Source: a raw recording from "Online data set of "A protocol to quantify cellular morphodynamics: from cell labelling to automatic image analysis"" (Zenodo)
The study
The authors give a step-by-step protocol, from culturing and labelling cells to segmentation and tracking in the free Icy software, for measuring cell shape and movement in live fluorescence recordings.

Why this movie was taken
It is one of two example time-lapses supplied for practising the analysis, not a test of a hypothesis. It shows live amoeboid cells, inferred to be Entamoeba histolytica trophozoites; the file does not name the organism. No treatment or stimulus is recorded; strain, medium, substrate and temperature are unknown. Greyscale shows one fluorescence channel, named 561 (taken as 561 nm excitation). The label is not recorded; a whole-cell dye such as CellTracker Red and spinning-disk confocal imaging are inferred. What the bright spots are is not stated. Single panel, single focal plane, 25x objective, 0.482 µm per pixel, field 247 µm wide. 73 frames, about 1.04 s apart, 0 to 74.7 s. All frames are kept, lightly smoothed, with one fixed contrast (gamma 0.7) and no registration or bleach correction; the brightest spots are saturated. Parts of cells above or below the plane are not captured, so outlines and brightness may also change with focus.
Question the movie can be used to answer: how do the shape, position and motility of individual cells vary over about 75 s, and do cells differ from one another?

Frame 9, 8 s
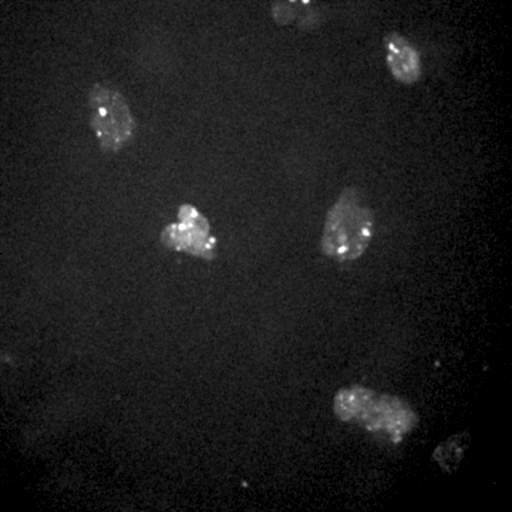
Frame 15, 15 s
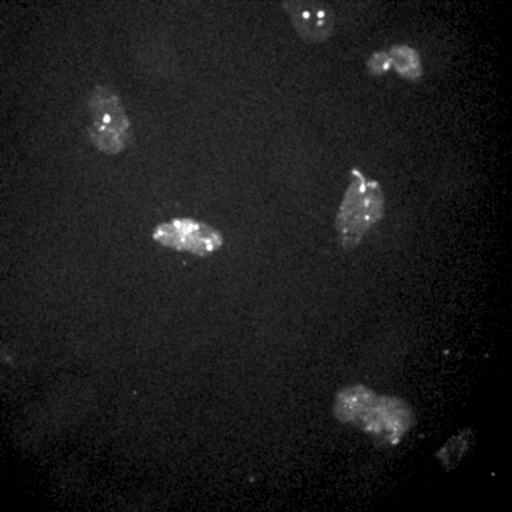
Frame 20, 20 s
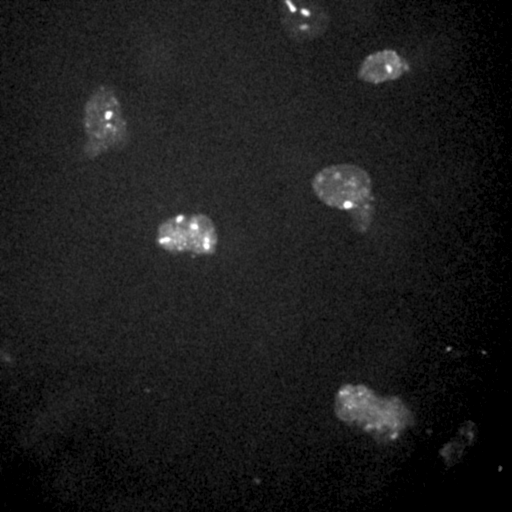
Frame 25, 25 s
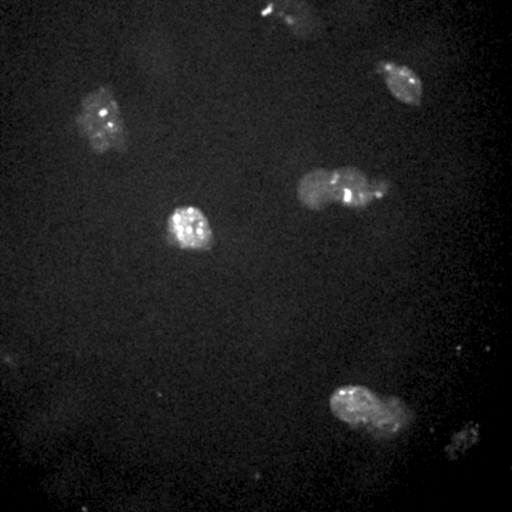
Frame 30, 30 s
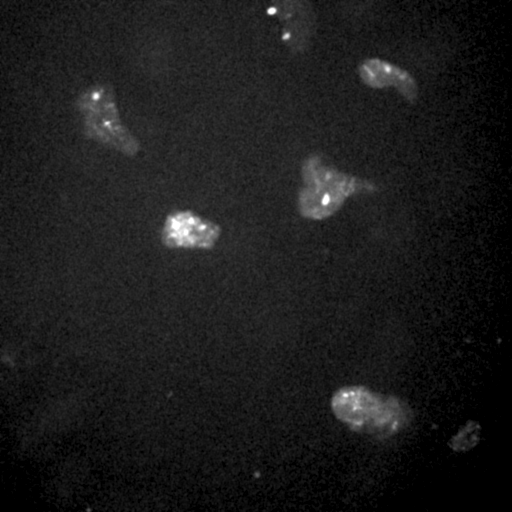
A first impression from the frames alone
Main blebs open at nearly regular intervals of about 7–8 s. Seen: new main lobes first open at about 7–8, 15, 23, 30, 36, 44–45, 50–51, 58, 66 and 75 s. That is ten openings with gaps of about 5–9 s and a mean near 7.5 s, although direction, neck width and pause length all vary. The cell fills, pauses and ruptures even when the new lobe opens at a steep angle to the last. Known: blebbing needs pressure build-up and cortex repair after each bleb. Inference: cortex reassembly plus contractile reloading may act as a relaxation oscillator that sets when a bleb opens but not where. The notes describe the cycle but not its regularity.

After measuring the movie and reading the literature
An amoeba bulges forward about every seven seconds
One crawling amoeba opened a big new bulge about every seven seconds, eleven times in 75 seconds, two of eight other cells showed a weaker rhythm, and a rhythm of about eight seconds was already published for the parasite this is thought to be.

What could not be settled comes first. The movie cannot separate a true oscillator from a long recovery followed by prompt random release: dead times of five frames or more fit the gaps (P 0.07-0.62). Pressure, cortex and myosin are not visible, so the proposed cause is untested.

The timing itself is real. In the central-right cell I viewed every frame and scored new lobes automatically as area well outside the previous outline. Eleven openings emerge in 75 s, with a mean gap of 7.26 s and a coefficient of variation of 0.15, nearly unchanged across thresholds. Without any onset scoring, gained area peaks at 7.1 s and interior brightness change, a proxy for streaming, at 7.2 s; both survive correction for nine cells (P 0.0004 and 0.002). Each cycle is a filling burst of 2-5 frames, then 2-4 quiet frames. The gaps are tighter than Poisson timing, dead times up to four frames, or randomly scattered pauses allow.

How general is it? Only this one of nine tracked cells is rhythmic by both measures. Two more, the top-right cell (6.8 s) and one of four cells in the second movie (8.0 s), pass for gained area (corrected P 0.03 each) but not for interior motion (0.12 each), and their event regularity depends on threshold. Six show no rhythm. Imaging faults are unlikely, since neighbours in the same frames are arrhythmic and no frames repeat. The two rhythmic main-movie cells stayed in phase for about six events and then drifted; a weak link between them is not fully excluded. Blebs outside the focal plane may be missed.

Successive lobes turn by 13-96 degrees, and turn size does not track the gap (r 0.15, P 0.68, n 10), which agrees with the reader's 'when, not where' but is weak evidence. A link between bleb size and the next wait (r 0.68) vanished when the first gap was dropped (r 0.37, P 0.33).

The best reading is a whole-cell pressure cycle with local weak spots, resting mainly on published work. BioFlow (PMC5569094) measured 7.9 ± 0.4 s between protrusions in ten freely moving E. histolytica, saw pressure build before a bleb, cited 8 s from micropipettes, and said the rhythm is visible in few videos. A review adds that one bleb reduces later ones across the cell (PMC9337749). The dataset record is silent on timing; the protocol paper could not be read. So this is a confirmation of a known rhythm in one clear cell, with species inferred. A cortex marker, faster imaging and myosin perturbation would be needed for the cause.

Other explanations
1. Long refractory time (5 frames or more) then prompt random release, no oscillator. Not excluded; about 45% as the better statistical description, and compatible with a pressure cycle.
2. Biochemical pacemaker (calcium or Rho/myosin) timing the blebs. Not testable here; about 20%.
3. Shared external driver (stage, flow, focus). Against: 6 of 9 cells lack the rhythm, and the background rectangle peaks at 15.6 s. For: the two rhythmic main-movie cells held a steady phase over the first six events (R 0.88; overall R 0.41), and their cross-correlation 0.42 slightly exceeds all 28 overlapping comparison segments (0.12-0.39). About 4%.
4. Scoring bias from the minimum bleb duration. It contributes, but the duration-preserving null still fails, P 0.002. About 4%.

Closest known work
Nearest: PMC5569094 (BioFlow, 2017; passages opened). Same: a section 'Periodicity in amoeboid migration' reports 7.9 ± 0.4 s between protrusions in freely moving E. histolytica (n = 10 cells, Fourier), plus 4.6 ± 1.1 s tied to the flow cycle; says the period is visible in only few videos; cites 8 s from micropipette work; text says Fig. 5 plots it. Differs: labelled actin flow instead of outline onsets; no refractory null or direction test in the passages read. Left as new here: only an outline-based onset list for one cell and its interval test.
PMC9337749 (opened): review stating that in E. histolytica one bleb reduces later blebs globally (citing Maugis et al. 2010, which is not in the open collection and was not read).
PMC11302856 (opened): describes E. histolytica blebbing as 'pseudorandom', citing Maugis; pressure gradients fill protrusions.
PMC7407079 (opened): protrusions per minute in E. histolytica; no periodicity in passages read.
PMC4632591 (opened): cyclical bleb pressurisation model, not amoeba timing data.
PMC4709586 (opened): actomyosin droplets deform non-periodically, as a Poisson process.
PMC12687775 (opened): Naegleria blebs, no period in passages read.

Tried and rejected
Rejected: Poisson timing and dead times up to 4 frames; randomly scattered pauses. Made unlikely: shared driver and threshold artefact. Dropped: load-dependent waiting (r 0.68 falls to 0.37, P 0.33, without the first gap); my earlier statement that all rhythmic cells make large discrete lobes, since o2_3 never exceeds 8% of its area in one step, whereas arrhythmic o2_2 reaches 23%, in a track that contains split fragments and so may be partly segmentation error. Not found: adjacent-interval memory (r -0.11). Negative cells: main bright, left and bottom; o2_1, o2_2, o2_4.

